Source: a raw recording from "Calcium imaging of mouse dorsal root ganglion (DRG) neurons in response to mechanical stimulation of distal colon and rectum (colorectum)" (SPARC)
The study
The authors image whole DRGs ex vivo, still connected to the colorectum, to characterise how colorectal sensory neurons respond to mechanical and chemical stimuli and where they lie.

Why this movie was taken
It is one of many recordings in a systematic survey, not chosen for what it shows, and may be uneventful. L6 DRG, female mouse, 17.5 weeks, zymosan group. VGLUT2 sensory neurons express GCaMP6f (brighter when calcium rises); widefield. The stimulus, read from the file name, is fluid flow along the colorectal lining (mucosal shear); onset times are not recorded. Only a small share of the neurons serve the colon. Top: fluorescence, reduced in size. Bottom: same field, aligned, showing each spot's rise over baseline relative to its surroundings (black none, white 4%), lightly smoothed in space and time. It hides field-wide changes; focus shifts, movement or debris can light it up, and rings or crescents during shifts are probably dust. 175 frames, 0 to about 35 s (timed from this mouse's other recordings); one frame in 12 kept, so brief events may be missed. Scale not recorded.

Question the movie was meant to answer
Do any neurons in this ganglion change calcium during the recording with mucosal shear, and if so which, when and for how long?

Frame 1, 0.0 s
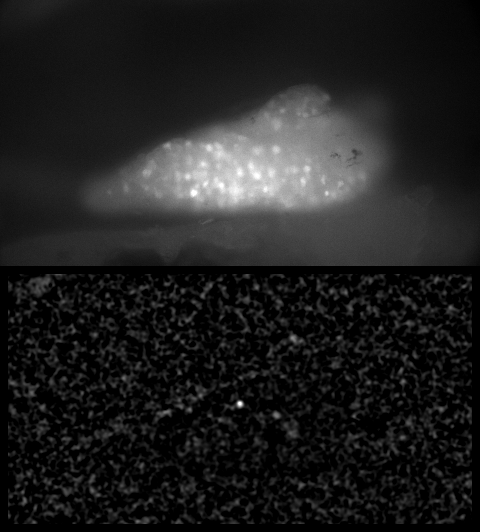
This is a whole L6 dorsal root ganglion holding the cell bodies of sensory neurons, still wired to the colorectum. Each neuron has a peripheral axon ending in tissue and a central branch that would normally run to the spinal cord. When shear along the mucosa deforms a sensitive ending, mechanically gated channels can depolarise it. Spikes that travel back to the soma then open voltage-gated calcium channels, and GCaMP6f brightens. Most somata here serve skin, muscle or other viscera, so at most a sparse response is expected. Zymosan is used elsewhere to sensitise colonic afferents, which might raise excitability.

The VGLUT2 neurons crowd the main body of the ganglion and a smaller lobe at its edge, with a paler, cell-poor region that is probably mostly axons. Their uneven resting brightness reflects expression, depth and resting calcium, so a bright soma is not necessarily a firing one.

The ganglion is mostly quiet, but one compact, soma-sized spot near the upper margin of the cell-rich band is already above its baseline, so probably one neuron has raised calcium. A weaker rise overlies a visible soma nearby; a faint one beyond the small lobe lies off the tissue and is unlikely to be neuronal. With onset unknown, the active spot could be spontaneous or evoked.

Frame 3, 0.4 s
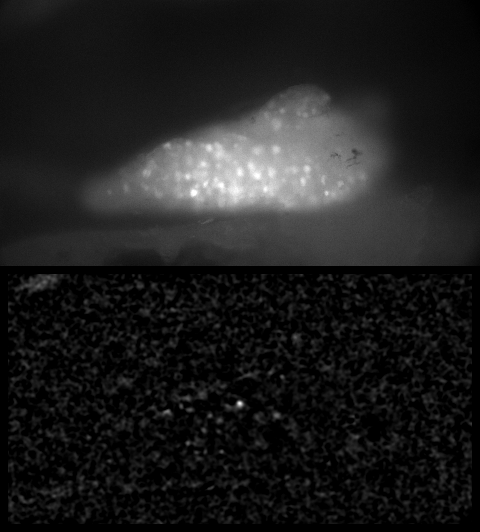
The one probably active neuron, at the upper margin of the cell-rich band, still holds its calcium above baseline, though its spot is slightly dimmer and smaller than at the start. This could be the early falling phase of a transient that began before the recording, as pumps and exchangers clear calcium and GCaMP6f releases it. But 0.4 s is short and the display is smoothed in time, so a held plateau fits too. The nearby soma with the weaker rise has also faded a little.

No other neuron has convincingly joined in. Faint specks over several somata in the band show more clearly than in the noisier first frame, but the ganglion's upper edge and a structure lying outside the tissue are lit with them, so tissue sitting slightly off its usual position is likelier than many neurons firing together. The off-tissue signal beyond the small lobe has weakened by about half, and with no soma beneath it a non-neuronal source remains likely. Nothing yet ties the active neuron to shear.

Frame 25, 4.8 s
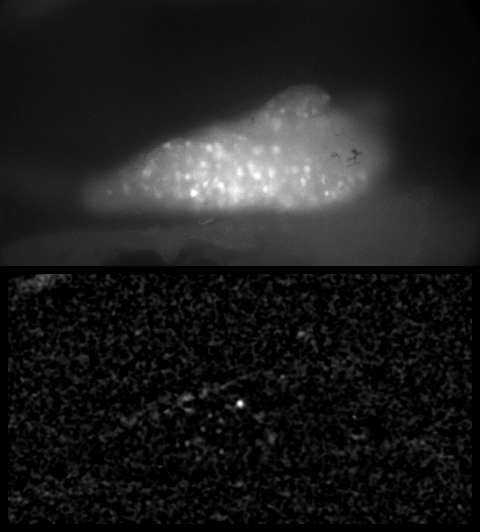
The active neuron is firing in repeated bouts rather than running down a single transient. Its calcium is high again at 0.8 to 1.0 s, falls close to baseline by 1.8 s, peaks afresh at 2.4 s (about 7%), falls by 3.0 s, then jumps at 3.4 s and builds to a plateau of about 9% from 4.4 s. Each new rise takes a few tenths of a second, as expected when spikes reopen voltage-gated calcium channels, while each fall is slower, as pumps and exchangers clear calcium and GCaMP6f dims. The final build-up suggests calcium from closely spaced spikes adding up.

A second neuron fires too. It lies at the ganglion's upper margin, farther from the small lobe and beside a brighter soma. Its signal rises to about 7% between 1.2 and 1.8 s, then decays with a half-time near 0.6 s, while the first neuron is falling, so tissue movement shared by both is a poor explanation.

A deeper soma in the band flickers differently: it rises and falls with part of the off-tissue signal beyond the small lobe, favouring slight local movement. With onset unknown, both active neurons may be firing spontaneously.

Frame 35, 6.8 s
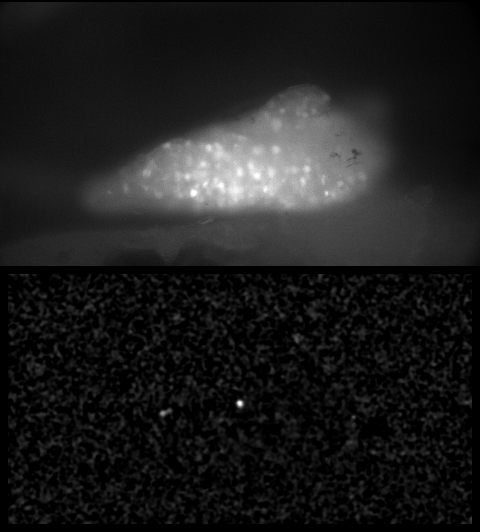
The first neuron ends one bout of firing and starts another. Its calcium holds at about 9% to 5.2 s, falls to about 2% by 6.2 s, then rises by more than 4% within 0.2 s at 6.4 s and is back near 9% at 6.8 s. The fall takes about 1 s, so a pause in spiking with ordinary calcium clearance and GCaMP6f decay is enough to explain it. It begins before the tissue moves, so movement is not needed to account for the dip.

The second neuron, at the upper margin farther from the small lobe, fires again as well. Its signal climbs from near baseline at 6.0 s to about 9% at 6.6 s and is still bright at 6.8 s over the same position beside a brighter soma.

Between 6.4 and 6.8 s the ganglion's upper edge and the specks over other somata fade together, so the whole tissue shifts slightly. In distension recordings of this mouse, similar shifts come in steps of about 5 s, matching the published distension protocol (PMC6513768), so this shift may mark the start of flow; that is an inference. The first neuron was already firing well before it, which argues against shear being its only drive.

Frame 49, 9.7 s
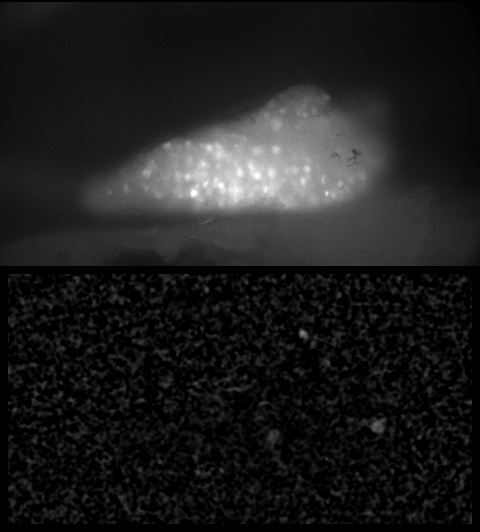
The first neuron fires once more and then falls silent. Its calcium falls from a peak near 7.0 s to about 4% at 7.6 s, rises again to about 7.5% at 7.8 s, then declines and reaches baseline by about 9.5 s, the first time it has done so in this recording. The rapid step up at 7.8 s fits one more burst of spikes, and the slow decline fits pumps and exchangers clearing calcium while GCaMP6f releases it.

The second neuron also runs down its transient, from about 7.5% at 6.8 s to 2% by about 8.2 s, a half-time near 0.8 s.

The tissue holds the new position it took at about 6.6 s, with the upper edge and the specks over other somata still dark. The deeper part of the band flickers without any clear firing: a soma and a diffuse glow light up at 8.6 to 9.0 s, and the neighbouring soma brightens as they fade by 9.7 s. This alternation favours local back-and-forth movement. A patch at the cell-poor edge starts rising at about 7.4 s, soon after the shift, and is larger than a sharply focused soma, so displacement and a deep, blurred neuron both remain possible.

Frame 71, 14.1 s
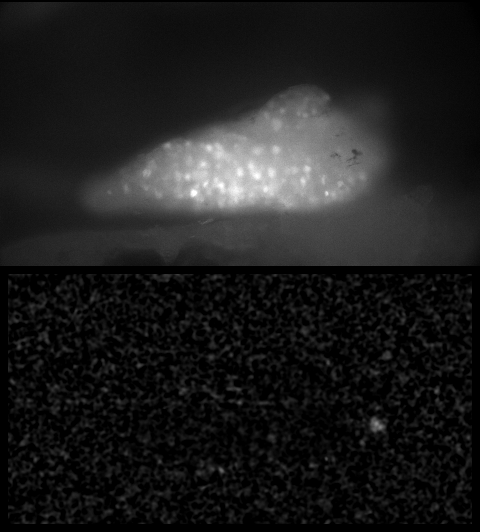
Both active neurons keep firing, now in brief separate bouts. The first, at the upper margin of the cell-rich band, rises by about 5% at 11.1 s and again by nearly 6% at 13.5 s. Each time its calcium climbs within about 0.4 s and returns to baseline in roughly 1 s, with a half-time of 0.6 to 0.8 s. The second, farther from the small lobe, rises to nearly 7% at 12.5 to 12.9 s and is mostly cleared by 13.7 s. The fast rise and slower fall fit calcium entering through voltage-gated channels during one or a few spikes. The two fire at different moments, as neurons with separate spike trains should, and the first is now much less active than in the opening seconds.

The deeper soma brightens near 9.9, 11.1 and 13.7 s; when it is dark at 12.7 to 13.3 s, a neighbouring soma and glow light up instead. These signals alternate in step with the off-tissue one, favouring small back-and-forth shifts over calcium entry.

The patch at the cell-poor edge reaches a plateau from about 10 s. A deep, blurred soma firing steadily could hold it, but with no clear soma and debris close by, a lasting displacement remains plausible. No shear response is established.

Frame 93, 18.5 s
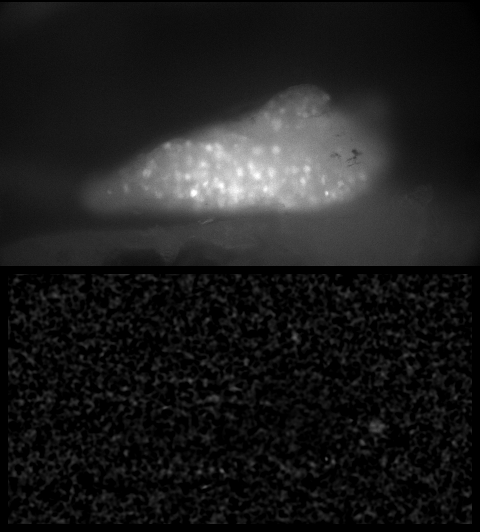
The two active neurons each fire again. The second, at the upper margin farther from the small lobe, jumps to about 7% at 15.3 s and declines over the next second or so. The first is silent from 14.7 s until it rises by nearly 5% at 17.1 to 17.5 s, and is back at baseline by about 18.1 s. A quick rise with a slower return, in cells that have done the same before, is best read as short bursts of spikes followed by calcium clearance. The second neuron's rise at 15.3 s comes with almost no change elsewhere in the ganglion, which makes tissue movement an unlikely cause.

The deeper soma lights up at 16.3 and 17.7 s and is lost at 17.1 and 18.5 s, after a diffuse glow beside it at 14.9 s. That on-off pattern, alternating with the glow, again favours tissue movement.

The patch at the cell-poor edge holds while those signals flicker, then is somewhat weaker at 18.5 s. A deep, out-of-focus neuron firing more slowly could dim this way, yet no soma is resolved there, and a small displacement fits too. Nothing links any of these signals to shear.

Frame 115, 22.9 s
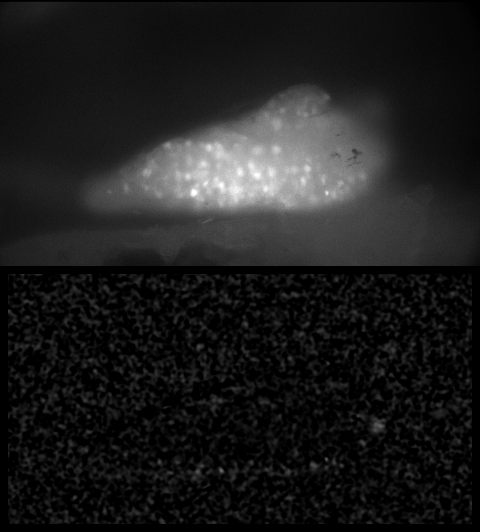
The first neuron resumes firing with two clear bouts. Its calcium jumps by about 5% at 18.7 s and, before it has cleared, climbs further to about 8% at 19.5 s, so calcium from successive spikes adds up; it is back near baseline by 20.5 s. A second bout lifts it by about 6% within 0.2 s at 21.3 s and clears by about 22.5 s. The spot occupies exactly the position that was active in the opening seconds, so this is the same cell.

The second neuron, farther from the small lobe, also fires: it rises to about 6% at 20.9 s, while the first is quiet, and declines over about 1.5 s. Rises at separate times in two somata, each fast up and slow down, favour real spike-driven calcium entry over a rhythmic movement shared by the tissue.

The deeper region still alternates with the off-tissue signal, as at 19.3 s when its neighbouring soma lights beside a dark patch, so movement explains that part.

The patch at the cell-poor edge stays raised throughout, so its dip at 18.5 s was not the start of a decline. A deep, tonically active neuron remains possible, but no soma is resolved. Nothing is tied to shear.

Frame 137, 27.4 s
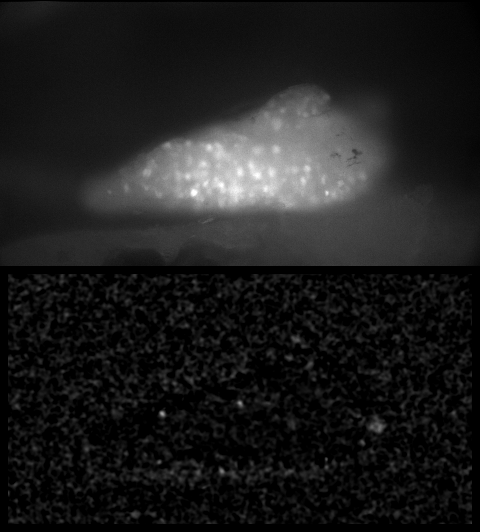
Both active neurons fire again after a quiet spell of several seconds. The first, nearer the small lobe and in the position that has been active from the start, is at baseline from about 22.5 to 25.9 s. Its calcium then rises in two steps, to about 4% at 26.3 s and 8% at 26.7 s, as if spikes came close enough together for calcium to add up, and it is already declining at 27.4 s. The second, farther from the lobe and beside a brighter soma, rises to about 5% from 26.9 s and is still high at 27.4 s. Rapid entry through voltage-gated channels would give such compact rises, and both are present while the off-tissue signal and the deeper glow fade.

The tissue also shifts slightly in this period, with specks strengthening along the lower margin, so part of the second neuron's signal could be displacement; its match in place and shape to its earlier transients argues that most of it is calcium.

The deeper region flickers again, its neighbouring soma at 24.5 s and the deeper soma from 25.3 to 26.7 s, in step with the off-tissue signal, favouring movement. The patch at the cell-poor edge still holds, with no resolved soma. Nothing is tied to shear.

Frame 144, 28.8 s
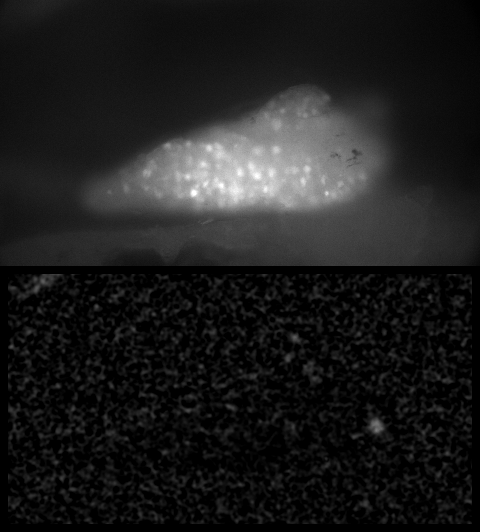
The two active neurons clear the calcium from their latest bouts. The first, which peaked at about 26.7 s, returns to baseline by 28.2 s; the second, which peaked near 27.1 s, is mostly cleared by 28.4 s. Both fall smoothly over about a second, as pumps and exchangers remove calcium and GCaMP6f releases it, at the same pace as their earlier isolated transients. Fading together here only means that two bouts happened to start within about half a second of each other.

At 28.6 to 28.8 s the whole ganglion shifts back toward the position it held before about 6.6 s: the upper edge and a structure in a far corner light up again, thin arcs appear along the upper margin, and the lower-margin specks fade. Similar shifts mark the end of each distension step in this mouse, so this may be the end of the flow, about 22 s after it began; that is an inference. Neither neuron rises at the moment of the shift.

The deeper soma brightens weakly at 28.2 s and is lost by 28.6 s, still alternating with the off-tissue signal. The patch at the cell-poor edge persists through the shift to 28.8 s, with no resolved soma.

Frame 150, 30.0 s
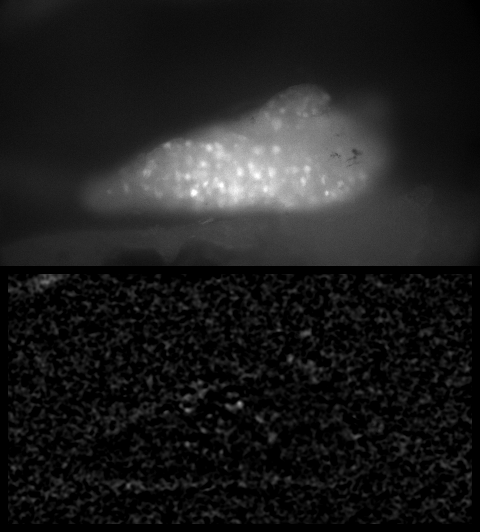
The first neuron fires another brief bout after the tissue has shifted. Its calcium is at baseline until 29.4 s, rises by nearly 5% at 29.6 s and is still raised at 30.0 s, in the same place as all its earlier bouts. Arcs flank it from 29.0 s, but they were present before the rise, so the compact spot is best read as spike-driven calcium entry. The second neuron stays silent.

The patch at the cell-poor edge, steady since about 10 s, holds to 29.2 s and then fades to near background by 30.0 s. A deep neuron that stops firing could clear its calcium over about a second like this. However, the fade follows the tissue shift at 28.8 s by only about half a second, just as its rise followed the shift at 6.6 s, and a thin curved line appears beside the nearby debris, so displacement is at least as likely. No soma was ever resolved there.

The deeper soma's neighbour and the glow beside it rise at 29.0 to 29.4 s beside a dark patch, then fade, while the off-tissue signal beyond the small lobe peaks too, again favouring local movement. Nothing is tied to shear.

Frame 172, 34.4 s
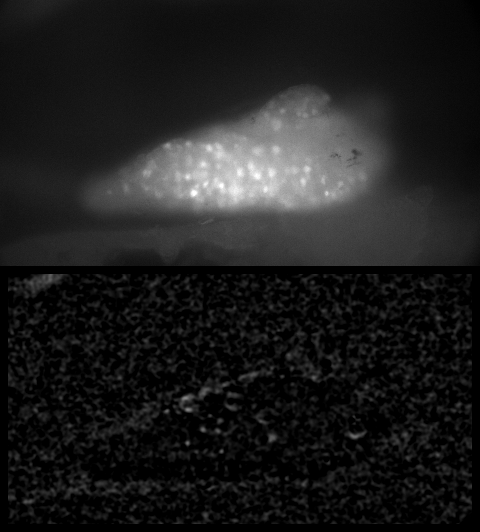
The first neuron fires once more and then goes quiet. After the bout at 29.6 to 29.8 s its calcium declines to baseline by about 31.4 s, jumps by about 6% at 32.0 s and decays to near baseline by 33.6 s. The rise is complete within about 0.2 s and the fall takes over a second, the same course as in its earlier bouts and in the same place, so spike-driven calcium entry is the best reading. The deeper soma and the off-tissue signal peak at about the same time, but they flicker with each other throughout and usually without this neuron, so the coincidence carries little weight. The second neuron stays silent.

The tissue keeps the position it took at about 28.8 s, with its whole upper edge raised, arcs in fixed positions along the upper margin and a crescent beside the debris. Calcium entry would fill individual somata, not outline the tissue, so these mark displacement. The patch at the cell-poor edge stays dark. The deeper soma comes and goes, reappearing at 34.4 s, which still favours movement.

The first neuron has now fired before, during and after the long displacement, so if that marks the flow, its firing does not depend on shear.

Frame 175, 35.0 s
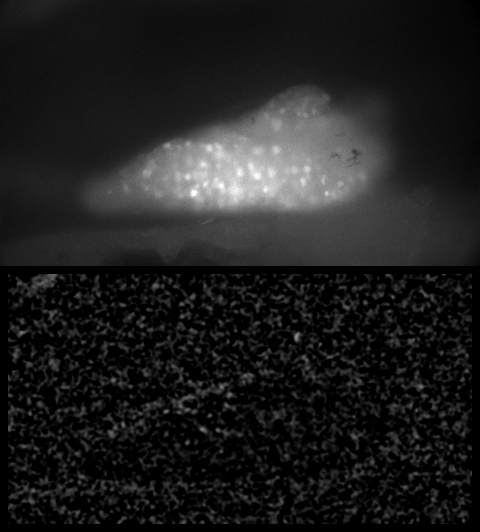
The ganglion shows no new neuronal calcium rise as the recording ends. Both active neurons stay at baseline from 34.4 to 35.0 s, which is unremarkable given that each has paused for several seconds before.

The tissue keeps the position it has held since about 28.8 s. Its upper edge, the upper-margin arcs and the crescent beside the debris remain raised to the last frame; they look fainter at 35.0 s mainly because that frame is noisier, so a sudden return toward the baseline position or focus is not supported.

The deeper soma fades by 34.6 s and stays low, while its neighbouring soma and the spot just beyond the small lobe rise in its place and are still up at 35.0 s. This is the same alternation seen throughout and favours local movement; the spot beyond the lobe lies off the tissue, so it is unlikely to be a neuron.

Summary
The L6 ganglion holds VGLUT2 sensory neurons whose peripheral axons end in tissues that include the colorectum. When a stimulus excites an ending, spikes can reach the soma, open voltage-gated calcium channels and brighten GCaMP6f; pumps and exchangers then restore resting calcium.

Here most somata kept steady calcium, but two neurons at the upper margin fired repeatedly. The first was already raised at 0 s, was active almost continuously to about 8 s, including a plateau of about 9% from 4.4 to 5.2 s, then fired briefer bouts near 11.1, 13.5, 17.3, 19, 21.4, 26.7, 29.7 and 32.1 s. The second, farther from the small lobe, fired near 1.7, 6.6, 12.7, 15.4, 20.9 and 27.1 s. Their rises took a few tenths of a second and their isolated transients halved in about 0.4 to 1 s.

The whole tissue shifted at about 6.6 s and largely back at 28.8 s. The flickering deeper soma alternated with its neighbour in step with an off-tissue signal, so it reflects local movement. A patch at the cell-poor edge rose and fell just after the two shifts and overlay no resolved soma.

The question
Yes: two neurons changed calcium, at the times above, by about 5 to 10%, each bout lasting about 1 to 2 s except for the first neuron's long early activity. Other brief or weak responses could have been missed. The flow times are not recorded, but all three shear recordings of this ganglion show a tissue shift starting at 6.0 to 6.6 s, and two of them a return about 22 s later; in the distension recordings the shifts follow steps of about 5 s, as in the published protocol (PMC6513768). If the shift marks the flow, the first neuron was most active before it, less active during it and still firing after it, so shear did not start its firing. The second fired before and during the shift and not after 28.4 s, but it also fires in a distension recording of the same focal plane before the first step. Neither is therefore an established shear response, and ongoing activity is the better reading.

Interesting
1. Two neurons fired on their own schedules without an evident trigger. Zymosan produces colorectal hypersensitivity in mice (PMC3477568), so sensitised colonic afferents are one guess; neurons whose axons were cut in dissection are another. I am confident of the calcium rises and unsure of their cause. Full-rate traces, unstimulated recordings with and without zymosan, retrograde labelling from the colon and lidocaine on the nerve would test this.

2. The first neuron's average signal was about 6% before the shift at 6.6 s and about 2% during and after it, so its firing slowed around the likely onset and did not recover afterwards. Chance drift in ongoing firing is as likely as an effect of flow; confidence is low from one trial. Repeated trials with logged onset would separate them. In the distension recording of the same plane this neuron was silent, so its activity comes and goes.

3. The patch at the cell-poor edge rose about 1 s after the first shift and fell within about 1 s of the second. It is roughly five times the area of the first neuron's spot. A deep, tonically firing neuron is possible, but the link to the shifts favours displacement; confidence in a neuron is low. Confocal or two-photon imaging with a calcium-insensitive reference label could locate a soma and separate calcium from movement.

